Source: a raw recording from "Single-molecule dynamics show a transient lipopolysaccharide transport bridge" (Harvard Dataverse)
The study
The authors label one subunit at a time (LptA, B, C, D or E) of the machine that carries LPS from the inner to the outer membrane, and record single molecules in bacteria (inferred to be live Escherichia coli) to study their movement and spot lifetimes.

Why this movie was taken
It is one of many recordings, collected to compare LptA with and without induced LptC(G153R), a mutant with disrupted LptA binding. This is the uninduced control; no stimulus is given during filming. Grey spots are fluorescently labelled LptA, a periplasmic subunit (tag and dye unknown). Single panel; cell outlines are not shown. TIRF lights only the cell side next to the coverslip. 150 frames, about 0.10 s apart (0 to 15.2 s), are the start of a 41 s recording. The field is a spot-rich 30.7 µm crop, 0.080 µm per pixel, smoothed, background-subtracted, with fixed contrast; no drift or bleach correction. Spots are diffraction-limited and may vanish by bleaching, blinking or leaving the lit zone; some may be dye on the glass. Brightness and spot counts cannot be compared between movies.

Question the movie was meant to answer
How do individual LptA spots behave over time when the LptC mutant is not induced: does each move or stay in place, and for how long is it visible?

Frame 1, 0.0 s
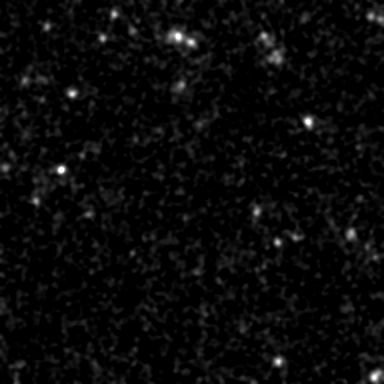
LptA is the periplasmic link in the machine that supplies a Gram-negative cell's outer membrane with LPS. In *E. coli*, other work shows that the ATPase LptB, with LptF and LptG, lifts LPS out of the inner membrane and passes it to LptC. LptA's grooved β-jellyroll then joins LptC to LptD, which sits with LptE in the outer membrane, so LPS can slide across the periplasm along a continuous protein bridge. LptC(G153R) disrupts LptA binding, but here it is not induced, so bridges should be able to form, presumably through normal LptC.

The recording tests how long LptA stays in place. A bridged molecule, held at both membranes, should barely move, whereas free LptA should diffuse through the periplasm fast enough to smear within a frame.

About twenty labelled LptA spots stand out, most of them compact, including isolated bright ones and a few close pairs that may share a cell. Compact spots suggest molecules that moved little during the exposure, as expected for bridge-bound LptA, though dye stuck to the glass would look the same. The fainter, broader patches could be mobile LptA, overlapping molecules or protein deeper in the lit zone. One frame cannot show movement or lifetime, so bound and free states remain unassigned.

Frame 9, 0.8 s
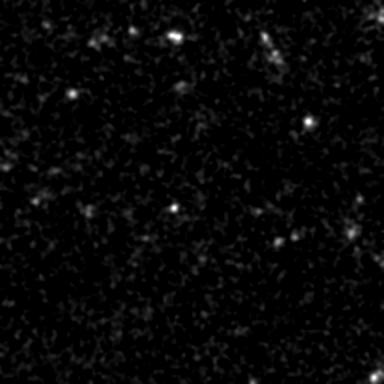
Much of the labelled LptA is held in place rather than roaming the periplasm. Several bright spots, including isolated ones, stay within roughly 0.1 µm of where they began for 0.8 s. Periplasmic proteins typically diffuse several tenths of a micrometre per 0.1 s frame, so free LptA should have left these positions. Anchoring to LptD, as part of a bridge, probably explains this, but dye on the glass would also persist.

Other LptA signals are short-lived. One bright spot stays compact and fixed through 0.4 s, collapses to a diffuse glow by 0.5 s, returns weakly at the same site at 0.7 s, then fades again. The weak return favours blinking or local release and recapture over simple bleaching. Another spot dims at 0.1 s and is lost by 0.3 s. A new compact spot appears within one frame at 0.6 s and holds its position to 0.8 s, possibly LptA being captured, though a dye switching on is equally possible.

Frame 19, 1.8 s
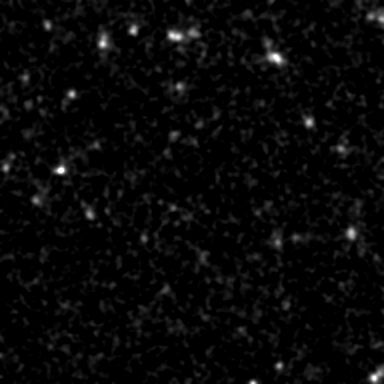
Much of the labelled LptA still behaves as tethered: several bright spots, including isolated ones, stay at their sites to 1.8 s, as expected for molecules held in bridges, although dye stuck to the glass remains possible.

Other sites switch on and off. The isolated spot that appeared at 0.6 s holds still but flickers through 1.7 s, then drops almost to nothing at 1.8 s with no sign of moving away. Such an abrupt fall fits bleaching, blinking or release into fast diffusion. The site that went dark around 0.5 s regains a compact spot at 1.1 s, nearly loses it at 1.4–1.5 s, and is bright again by 1.6 s, always within about 0.1 µm. Blinking of one anchored molecule is the simplest reading; rapid rebinding is less certain.

In a close pair, one diffuse signal sharpens into a bright spot within one frame at 1.2 s and stays within a few tenths of a micrometre. Mobile LptA may have been captured there, or a dye may have switched on. Its neighbour, about 2 µm away, remains clear until 1.4 s and only then fades, so the two are separate molecules and the new one did not come from the neighbouring site.

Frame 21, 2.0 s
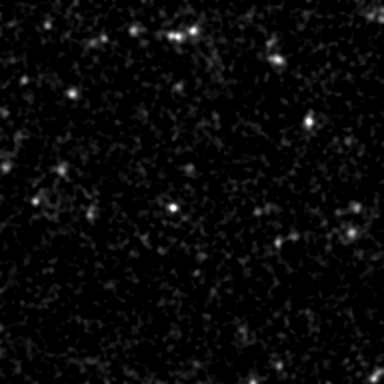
LptA reappears at a site it already occupied while other molecules keep their places. The isolated spot that dropped almost to nothing at 1.8 s is back at full brightness at 1.9 s, within about 0.1 µm of its earlier position, and stays there at 2.0 s. A gap of a single frame followed by a return to the same place rules out bleaching of a single molecule there and favours a dye blink on an anchored one. Release followed by capture at the same bridge would have to be very fast, and no approach is visible.

A second spot appears at 1.9 s, about 2 µm from a persistent one, and remains, dimmer, at 2.0 s. A third lasts only the 1.9 s frame, too brief to separate a short pause from a blink.

Two bright LptA signals weaken between 1.9 and 2.0 s: one remains as a dim glow in place, the other as two weak patches. That could be partial release, bleaching of one of several dyes, or flicker. Other isolated spots stay fixed, consistent with continued anchoring.

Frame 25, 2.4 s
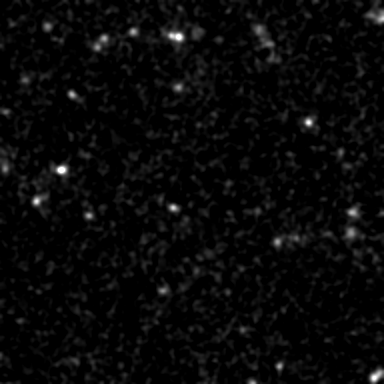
LptA is lost from one bright site without a visible path of escape. The spot that had been bright since 1.2 s stays compact through 2.1 s, weakens at 2.2 s and is gone by 2.3 s; faint patches are left in a line nearly 3 µm long, about the length of one cell. Most of these patches mark places where dim LptA already lay along the same line before this spot lit up, so they need not be molecules released from it. One patch near the far end at 2.4 s could be mobile LptA, but bleaching or blinking at the bright site explains the loss equally well. In the close pair nearby, a bright LptA signal fades over 0.2 s and leaves only a diffuse glow by 2.4 s.

Elsewhere, an LptA site that was dim at 2.0 s turns bright at 2.1 s and holds its place to 2.4 s. An isolated bright spot dims at 2.1–2.2 s, then recovers at the same position, which favours dye flicker on a held molecule over release. A new isolated spot appears at 2.2 s and shifts by a few tenths of a micrometre, perhaps LptA that is only loosely held, although its position is uncertain when so dim. Several other spots remain fixed, as expected for tethered LptA.

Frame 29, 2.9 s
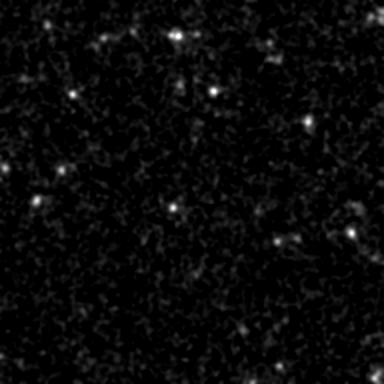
Most held LptA stays put, but one molecule appears, pauses and then seems to move. About 2.7 µm from a faint LptA signal, an isolated compact spot appears at 2.7 s, stays within about 0.15 µm at 2.8 s, then lies some 0.4 µm away at 2.9 s while its neighbours hold position. A step that size argues against dye fixed to the glass. LptA carried by an unanchored membrane partner such as LptC, or briefly released and recaptured, could do this, as could one molecule replacing another.

Elsewhere, a bright LptA spot falls to a weak glow at 2.6–2.7 s, recovers at the same site by 2.8 s, then dims again, favouring dye flicker over release. Two other isolated LptA spots last through 2.7 s and are lost by 2.8 s, through bleaching or release. In a pair 1.7 µm apart, both sites are compact at 2.6 s; one persists while the other fades to a broad patch, possibly LptA loosening from its bridge.

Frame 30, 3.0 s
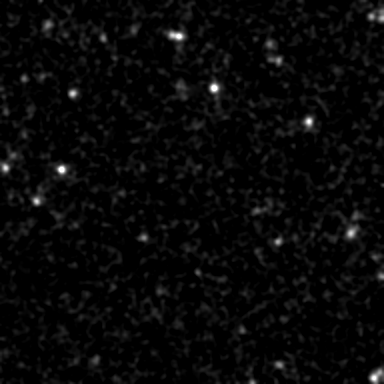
One LptA molecule now looks mobile rather than anchored. The spot that seemed to jump 0.4 µm by 2.9 s shifts roughly another 0.25 µm by 3.0 s, while the nearby fixed spots move less than 0.1 µm. A second step by a still bright, compact spot makes replacement by another molecule less likely. Steps this size would suit a membrane protein better than free periplasmic LptA, so it may be riding on LptC or an inner-membrane complex not yet joined to LptD; two steps cannot prove that.

Elsewhere, an isolated bright LptA spot is lost within one frame, by bleaching, blinking or release. A weaker spot appears over 3 µm away, probably a separate molecule, because something faint was already there at 2.9 s. In a close pair, one LptA signal is lost while its neighbour stays put. Several other LptA spots hold their positions, one brightening in place, as expected for anchored molecules with flickering dye.

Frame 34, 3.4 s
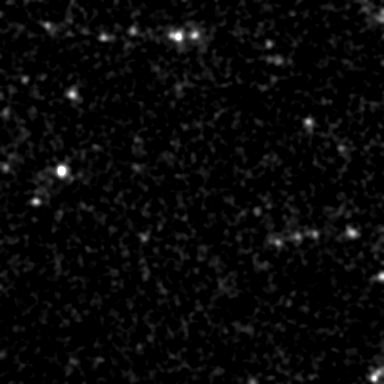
The track of the one LptA that seemed mobile ends here: it is gone by 3.1 s, with no compact spot nearby through 3.4 s. Bleaching, or release into faster diffusion, could explain this, so whether it rode on a membrane partner stays unresolved.

LptA also appears at new fixed sites. Along a line about 3 µm long, roughly one cell length, a weak site shows from 3.1 s, and another brightens at 3.3 s and holds within about 0.1 µm at 3.4 s. If this is one cell, several bridges could be occupied at once, though no outline confirms it. A new spot also appears about 1.4 µm from a persistent one at 3.3 s and remains.

Elsewhere, an LptA spot that had been faint brightens at 3.1 s, holds still through 3.3 s, then is lost while its neighbour stays. Such a visit of about 0.3 s could be brief binding or a dye blink. Another site dims at 3.1 s, then recovers in place, favouring flicker on held LptA.

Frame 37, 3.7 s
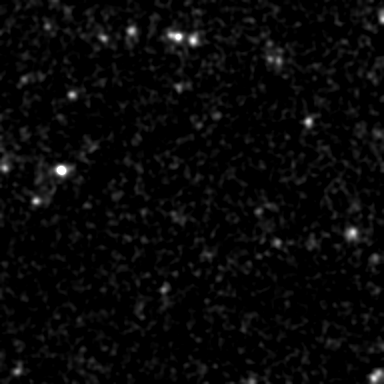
LptA keeps only part of its hold along the roughly 3 µm line of sites. One end site stays in place, dimmer, to 3.7 s, while the other two blur by 3.6 s and are nearly gone by 3.7 s. The blur suggests molecules loosening and spreading before they are lost, although fading dye could look similar. This weakens the idea that several stable bridges were occupied there; brief captures fit better.

One bright LptA spot, about 1.3 µm from a neighbour that holds position, shifts some 0.2 µm by 3.5 s and about 0.4 µm in all by 3.7 s. It stays compact, as LptA on a membrane partner or a loosely confined bridge might, but overlapping molecules trading brightness could shift the spot too.

Another bright LptA spot is lost between 3.5 and 3.6 s, by bleaching or release. A weak new site appears at 3.5 s and holds to 3.7 s. The brightest LptA and several others remain fixed, one dimming and then recovering in place, consistent with dye flicker.

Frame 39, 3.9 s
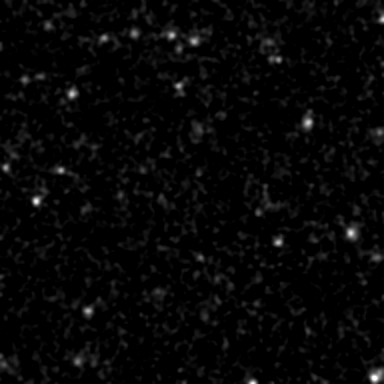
The brightest LptA site loses much of its signal without moving: it dims at 3.8 s and again at 3.9 s, leaving a weak compact spot within about 0.1 µm. Loss in stages at one place would suit several labelled LptA molecules bleaching or leaving one by one. The site has dipped and recovered several times before, however, so dye flicker on held LptA is the simpler reading.

The fixed neighbour of the moving LptA was itself a close pair, two spots about 0.5 µm apart that had kept their places since 0.0 s. The brighter of the two is lost between 3.7 and 3.9 s while the weaker stays put, by bleaching, blinking or release after nearly 4 s. A faint spot about 0.9 µm away at 3.9 s might be the displaced molecule, but could equally be another. The moving LptA remains a separate, compact spot through 3.9 s, dimmer and about 0.5 µm from where it lay at 3.4 s, which supports slow movement of one molecule.

An isolated LptA spot appears at 3.9 s where almost nothing showed before, by capture or dye recovery. Two weak sites fade, one into a diffuse patch, which hints at release. Several other LptA spots hold position, as expected for anchored molecules.

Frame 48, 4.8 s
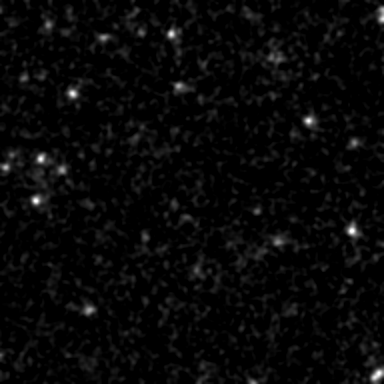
One LptA molecule looks briefly slowed, then lost from view. Between two fixed LptA spots, about 2.5 and 3.3 µm from each, a weak spot shows at 4.1 s, sharpens into a bright, compact one at 4.3 s and then breaks into weak patches by 4.5 s. It drifts about 0.4 µm in all, so it was not firmly held. A dim patch about 1.4 µm away at 4.7 s is gone by 4.8 s. A short pause of mobile LptA, followed by faster movement through the periplasm, would give this order, and simple bleaching would not explain the patches. Still, a blinking dye beside other mobile LptA remains possible.

Another LptA molecule appears by 4.5 s and is visible in each frame while it wanders; it lies about 0.7 µm from its start at 4.7 s and about 0.4 µm from it at 4.8 s, dimming on the way, perhaps on a membrane partner. The LptA that had been shifting beside the fixed pair fades by 4.1 s, returns within about 0.2 µm of its last place at 4.3–4.5 s, then is lost. Since it had been moving, slow roaming with a flickering dye fits better than firm holding. Elsewhere, LptA brightens at 4.8 s about 1.9 µm from a site that dims, with no visible path between them. Several isolated LptA spots stay fixed throughout, so long tethering coexists with short visits.

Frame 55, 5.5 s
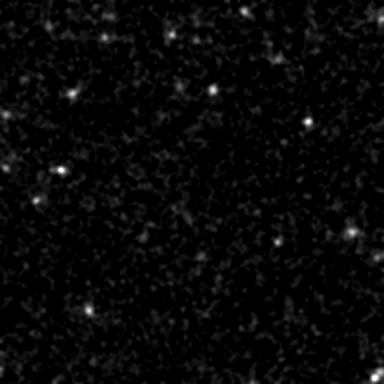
A mobile LptA molecule can be followed here while long-held ones stay put. The spot that appeared at 4.5 s stays compact and visible in every frame, brightens at 4.9 s, and lies about 0.6 µm away at 5.3 s while its fixed neighbour does not move; it is faint at 5.4 s and gone by 5.5 s. An unbroken track of 0.9 s makes replacement by a second molecule unlikely. Its pace, roughly 0.1 µm²/s, suits a membrane-bound complex better than free LptA: in E. coli, a simple inner-membrane protein diffuses at about 0.4 µm²/s and large membrane clusters at about 0.05 µm²/s (PMC4276291). It may therefore be riding on LptC or its inner-membrane partners.

Diffuse LptA patches at 4.8 s look compact again by 4.9 s and stay within about 0.1 µm to 5.5 s. These sites were already lit before, so this is recovery of held LptA, not a new capture.

The LptA that brightened at 4.8 s is lost by 4.9 s. The site 1.9 µm away dims and recovers repeatedly in place, favouring dye flicker on held LptA over exchange between the two sites. A new spot appears at 5.2 s and remains to 5.5 s. Another lights at 5.5 s within about 0.2 µm of where the stepping LptA was last seen at 3.0 s, which hints that LptA returns to that part of its cell. Several isolated LptA spots remain fixed, consistent with lasting bridges.

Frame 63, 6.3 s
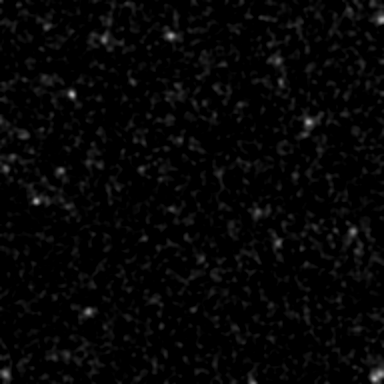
Held LptA persists while other molecules visit briefly. One diffuse LptA patch contracts to a compact spot at 6.0 s, blurs again by 6.1 s and is very dim by 6.3 s. This patch has glowed at the same place since the start, so flicker of loosely held or clustered LptA explains it better than a fresh capture.

Beside a fixed LptA spot, a second one shifts about 0.5 µm between 5.6 and 5.8 s. It then stays within about 0.15 µm to 6.0 s and is lost by 6.1 s. It lies where LptA had been roaming at 3.3–4.5 s, so mobile LptA pausing there is plausible, but another molecule could have replaced it. Elsewhere, a site brightens by 5.7 s, holds to about 6.1 s, then also disappears.

Two bright LptA spots are lost by 5.6 s without a visible path, through release, blinking or bleaching. Another dims in place from 5.8 s, and one dims and recovers in place by 6.0 s, favouring dye flicker on held LptA. Several isolated spots stay fixed to 6.3 s, as lasting bridges would, though dye on the glass would also persist.

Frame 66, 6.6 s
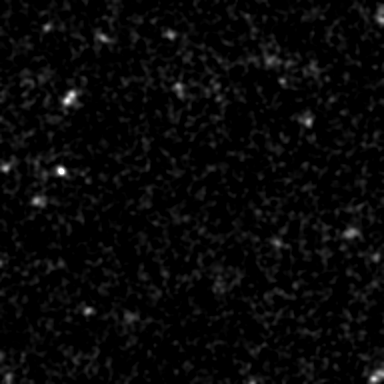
LptA brightens again at an old site while another gains a close neighbour. The site that has flickered since 0.0 s falls to a weak glow at 6.3 s, becomes the brightest spot in the field within one frame, by 6.4 s, and stays compact within about 0.1 µm to 6.6 s. It has made many such dips and returns without moving, so dye recovery on held LptA is likely, though capture of another molecule at the same bridge would look the same.

Next to a fixed LptA spot, a second one appears clearly at 6.6 s, about 0.6 µm away. The first keeps its place, so this is an added molecule, not a jump: either capture or a dye switching on. One frame cannot say whether it is held.

Elsewhere, the broad LptA patch that had faded at 6.3 s returns at 6.4 s, broadens by 6.5 s and looks elongated at 6.6 s around the same centre, perhaps loosely held molecules or more than one. Several isolated spots remain fixed, one dimming and recovering, as expected for tethered molecules.

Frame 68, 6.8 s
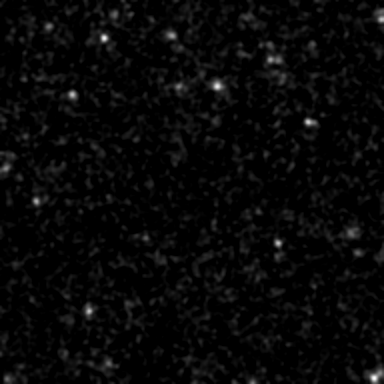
The flickering LptA site that had just become the brightest in the field goes dark: it dims in place at 6.7 s and is gone by 6.8 s, after being lit on and off at one position since 0.0 s. The weak intermediate could be a second molecule lost last, or one dye switching off partway through a frame. With no sideways movement or smear, bleaching, another blink and release remain open.

The close pair of LptA spots also becomes single by 6.7 s. The survivor stays within about 0.1 µm, so its partner was a brief visitor or a blinking dye.

Where only faint patches lay at 6.6 s, LptA forms a compact spot by 6.7 s and brightens at 6.8 s, shifting about 0.2 µm. It lies within about 0.3 µm of LptA seen at 3.0 and 5.5 s, so this part of the cell is visited repeatedly; capture of mobile LptA could do this, though its hold is not yet shown. Its neighbour, 3 µm away, brightens then dims in place, favouring flicker. Several other spots remain fixed, as for tethered LptA.

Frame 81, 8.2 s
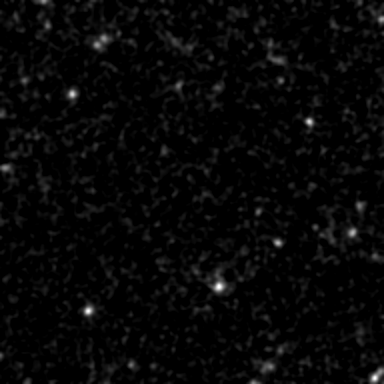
LptA is lost from two sites that had held it since the start. One isolated spot, fixed within about 0.1 µm since 0.0 s, fades at 6.9 s and is gone by 7.1 s. The surviving member of the early close pair stays until 8.1 s and is gone at 8.2 s. Both losses happen in place, so bleaching, blinking and release are not separable, but such stays far outlast the brief visits. The flickering site that went dark at 6.8 s flashes once at 7.7 s, exactly in place, then is dark again: a blink on a held molecule or a very short rebinding.

The candidate capture noted at 6.8 s fades at 6.9 s and is gone by 7.0 s, so that binding, if real, was brief. Another molecule is bright only around 7.0 s, a short visit or blink.

Faint, diffuse LptA lies around a previously dark site at 7.8–8.0 s, and by 8.2 s a bright, compact spot with a residual halo stands there. Mobile LptA caught by a bridge would concentrate its light this way, but a dye recovering beside other mobile molecules would look similar, and its hold is untested.

A flickering LptA site shows a partner about 0.7 µm away at 8.2 s. Both remain visible, so these are two molecules. Four isolated LptA spots keep their positions, one dimming near 8.0 s then recovering, as flickering dye on tethered LptA would.

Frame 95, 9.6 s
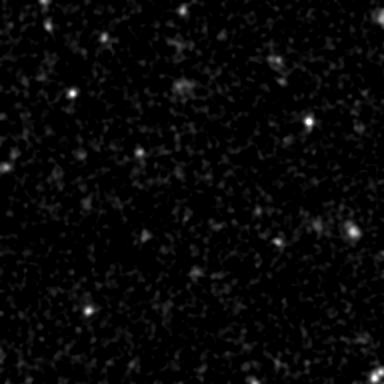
LptA did not stay caught at the halo-surrounded site: the bright spot is gone by 8.4 s. If this was capture by a bridge, it was very short; a blink beside mobile LptA is as likely.

The place visited at 3.0, 5.5 and 6.8 s lights again: LptA there is faint at 8.2 s, dark, weak at 8.7 s, bright at 8.9 s and lost by 9.0 s. A compact spot nearly 3 µm away then strengthens, but faint signal already sat there, so transfer along one cell is only a guess. By 9.6 s that second site holds a broad patch, as loosened or mobile LptA would.

Another LptA spot visits at 8.3–8.6 s, shifting about 0.25 µm before it is lost. At 9.6 s a compact spot appears about 1 µm from where it was last seen, perhaps LptA pausing again in the same cell, though a separate molecule is equally possible.

Of the LptA pair 0.7 µm apart, one is lost by 8.7 s while the other stays put. A new spot appears elsewhere by 9.4 s and holds to 9.6 s. One isolated LptA spot dims from 8.4 to 8.9 s, then recovers strongly in place, favouring dye flicker on a tethered molecule, while others remain fixed throughout.

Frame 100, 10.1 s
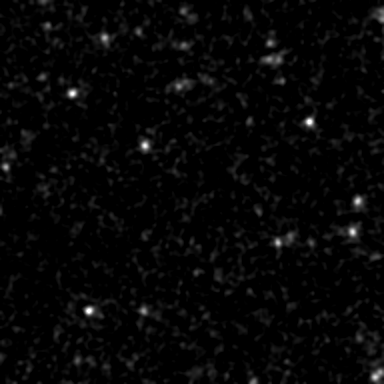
LptA seems to change anchoring site once here, while most held molecules stay put. The spot that appeared at 9.6 s keeps its position while dimming at 9.8 s. At 9.9 s it is gone and a weak, slightly spread signal lies about 0.7 µm away; by 10.0 s this is a bright, compact spot that holds to 10.1 s. The two are never seen together, so release from one bridge and capture by another nearby would fit, although loss of one molecule and lighting of a second remains possible.

Beside a fixed LptA spot, another shows at 9.8 s about 1.8 µm away, is lost, and a compact one appears at 10.1 s about 2.5 µm away. This may be mobile LptA pausing at different places or two separate molecules. A further site emerges at 9.9 s and stays in place to 10.1 s, perhaps a short binding visit.

Two isolated LptA spots dim and recover exactly in place, again favouring dye flicker on tethered molecules.

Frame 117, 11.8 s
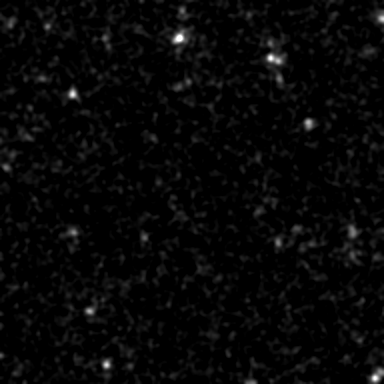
LptA wandering over a small region gathers at one place, a candidate for capture by a bridge. From 10.3 to 11.2 s one signal shifts within about 1.3 µm, alternately blurred and compact. At 11.3–11.5 s two compact spots are visible at once, about 1.2 µm apart, so at least two LptA molecules are involved. One is gone at 11.6 s; the other is bright by 11.7 s and remains at 11.8 s as an intense, slightly elongated spot. Mobile LptA stopping on a bridge, perhaps with a second molecule arriving beside the first, fits this order, but dye recovery beside other moving molecules would too.

Nearby, two sites about 0.7 µm apart, both dimly lit since the start, brighten in place from 11.6 s, more likely dye recovery or added LptA at existing sites than new ones.

The LptA spot that lit at 9.9 s holds within about 0.1 µm through 11.5 s, fades at 11.6 s and is gone by 11.7 s without shifting or smearing. If the earlier move was real, this second hold lasted about 1.7 s before bleaching, blinking or release. The compact spot seen at 10.1 s, 2.5 µm from a fixed neighbour, is gone by 10.4 s, so that stop was brief. Another LptA spot, bright by 10.4 s, keeps its site to 11.8 s despite dimming, as an anchored molecule with flickering dye would.

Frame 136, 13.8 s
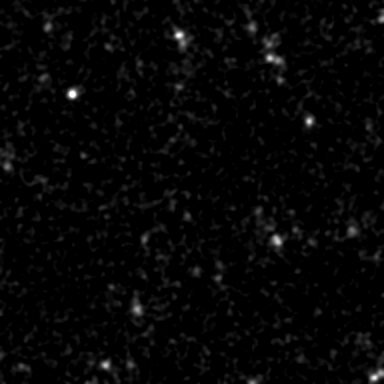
LptA stays at the candidate capture site for longer than free LptA should pause: its bright spot keeps within about 0.1 µm from 11.8 to 13.4 s. From 13.5 s its peak moves by about 0.2 µm, and a dimmer shoulder about 0.6 µm from it is visible by 13.8 s. This fits two LptA molecules close together, one fading while the other flickers, or one that is only loosely held. The two LptA peaks about 0.7 µm apart also persist, as expected for two held molecules.

The cleanest single stay ends here. The isolated LptA spot that lit at 3.9 s holds its site within about 0.1 µm through 13.1 s and is lost in one frame by 13.2 s, visible for about 9 s before release, bleaching or blinking. Another site, lit since the start, goes dark by 12.0 s and stays dark.

A separate LptA signal, already faintly visible about 4 µm from the isolated spot at 12.9 s, returns by 13.3 s and shifts a few tenths of a micrometre by 13.8 s, perhaps loosely held. Another appears at 13.0 s and dims while moving roughly 0.5 µm; it stays compact and is visible in every frame, as LptA on a slowly diffusing membrane partner would.

A weak LptA site brightens in place at 13.6–13.8 s, while two isolated spots dim and recover, consistent with dye flicker on tethered LptA.

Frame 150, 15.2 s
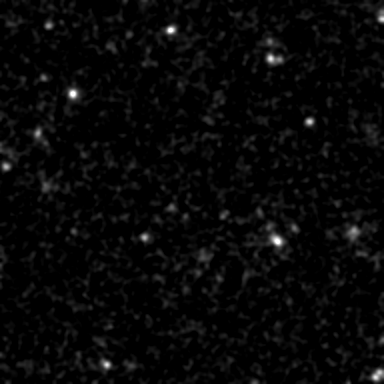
LptA at the candidate capture site changes position before it is lost. At 14.0 s the earlier peak is gone and a bright spot stands where the shoulder lay, about 0.6 µm away and 0.4 µm from the position held until 13.4 s; it stays within about 0.15 µm to 15.0 s and is gone by 15.1 s. A short move of one molecule or two neighbours lit in turn would both do this, so the stay of more than 3 s cannot be credited to one fixed molecule. From 14.6 s another LptA sits about 1.3 µm away; both are bright at 15.0 s and only the newcomer remains at 15.2 s. Because they coexist, this last loss is not a jump between bridges; it could be release, bleaching or blinking.

The wandering LptA that appeared at 13.0 s is followed to 14.7 s, having ranged over about 0.8 µm, and is then lost. It spreads at roughly 0.1 µm²/s, slow for free LptA and in the range reported for inner-membrane proteins and clusters (about 0.05–0.4 µm²/s; PMC4276291), so it may be riding on a membrane partner.

A long-held, weak LptA site becomes one of the brightest in the field from 14.3 s without moving, through flicker or added LptA. A previously dark site lights by 14.0 s and keeps its place to 15.2 s despite flicker, as newly held LptA would. The loosely held LptA dims away, with weak returns in place.

The pair about 0.7 µm apart and several isolated spots stay fixed. Without LptC(G153R) induction, long holding thus coexists with brief visits, though stuck dye is not excluded.

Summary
LptA is the periplasmic link of the LPS transport machine. Other work shows that LptB₂FG extracts LPS from the inner membrane and passes it to LptC, then LptA carries it to LptD–LptE in the outer membrane (PMC7237710). LptA in a complete bridge should barely move, while free LptA should blur within a frame.

Both lasting and brief LptA signals appear throughout. At about seven sites, several of them isolated, LptA stays at nearly the same place from 0.0 to 15.2 s, often dimming and recovering. Other sites lit at the start end in place, at about 3.8, 6.8, 7.0, 8.1 and 11.9 s. One isolated LptA spot both starts and ends within the clip, from 3.9 to 13.1 s, without moving. Many others last only 0.1–0.4 s. A minority move while staying compact (3.3–3.9, 4.5–5.4 and 13.0–14.7 s). A candidate capture held one position from 11.7 to 13.4 s, then shifted before its loss after 15.0 s. There was no clear overall change, as expected without a stimulus.

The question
Partly answered. Most bright LptA spots stay within about 0.1–0.2 µm while visible, and a minority shift 0.25–1 µm. The three best moving tracks spread at roughly 0.1 µm²/s, whereas held spots show no growing displacement. Visibility ranges from one frame to the whole excerpt. The frames at 0.0, 2.9, 4.8, 8.2 and 15.2 s show the lasting sites; 4.5–5.4 and 13.0–14.7 s show movement, 3.9–13.1 s one complete stay, 4.1–4.5 s a brief visit.

These times are not binding lifetimes. Bleaching and blinking also end spots, the longest are cut off by the clip, and successive molecules or dye on glass could sustain a site. In two other uninduced recordings that show cell outlines, 25 of 28 lasting sites lie on cells, so most such sites are probably cellular, but some stuck dye must be expected here too. Fast LptA is probably missed. This control alone cannot show what LptC(G153R) changes.

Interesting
1. LptA signal returns to sites that had gone dark or dim, within about 0.1 µm (for example 0.5–1.7 s, 1.8–1.9 s, 7.7 s and 8.4–9.6 s). Dye flicker on held LptA is likely; repeated capture at a stable bridge is possible. Two-colour imaging with LptD, plus dye-blinking controls in fixed cells, could separate them. Confidence: high for the return, low for rebinding.

2. Some LptA moves slowly while staying compact, most clearly in unbroken tracks at 4.5–5.4 and 13.0–14.7 s. The pace falls in the range reported for E. coli inner-membrane proteins and clusters (about 0.05–0.4 µm²/s; PMC4276291), so this LptA may ride on LptC or LptB₂FG not yet joined to LptD. Confidence: moderate for slow movement, low for the partner; co-tracking LptA with LptC or LptB at faster frame rates would test it.

3. Brief LptA visits cluster in small regions: one place lights at 3.0, 5.5, 6.8 and 8.9 s, within about 0.3 µm. A spot that sharpens at 4.3 s and breaks up by 4.5 s is another short visit, though it drifts about 0.4 µm. These could be failed or short-lived bridges, or one blinking molecule. Confidence is low. Stroboscopic tracking with cell outlines, with and without LptC(G153R) and with LptD depleted, would show whether such visits need binding partners.

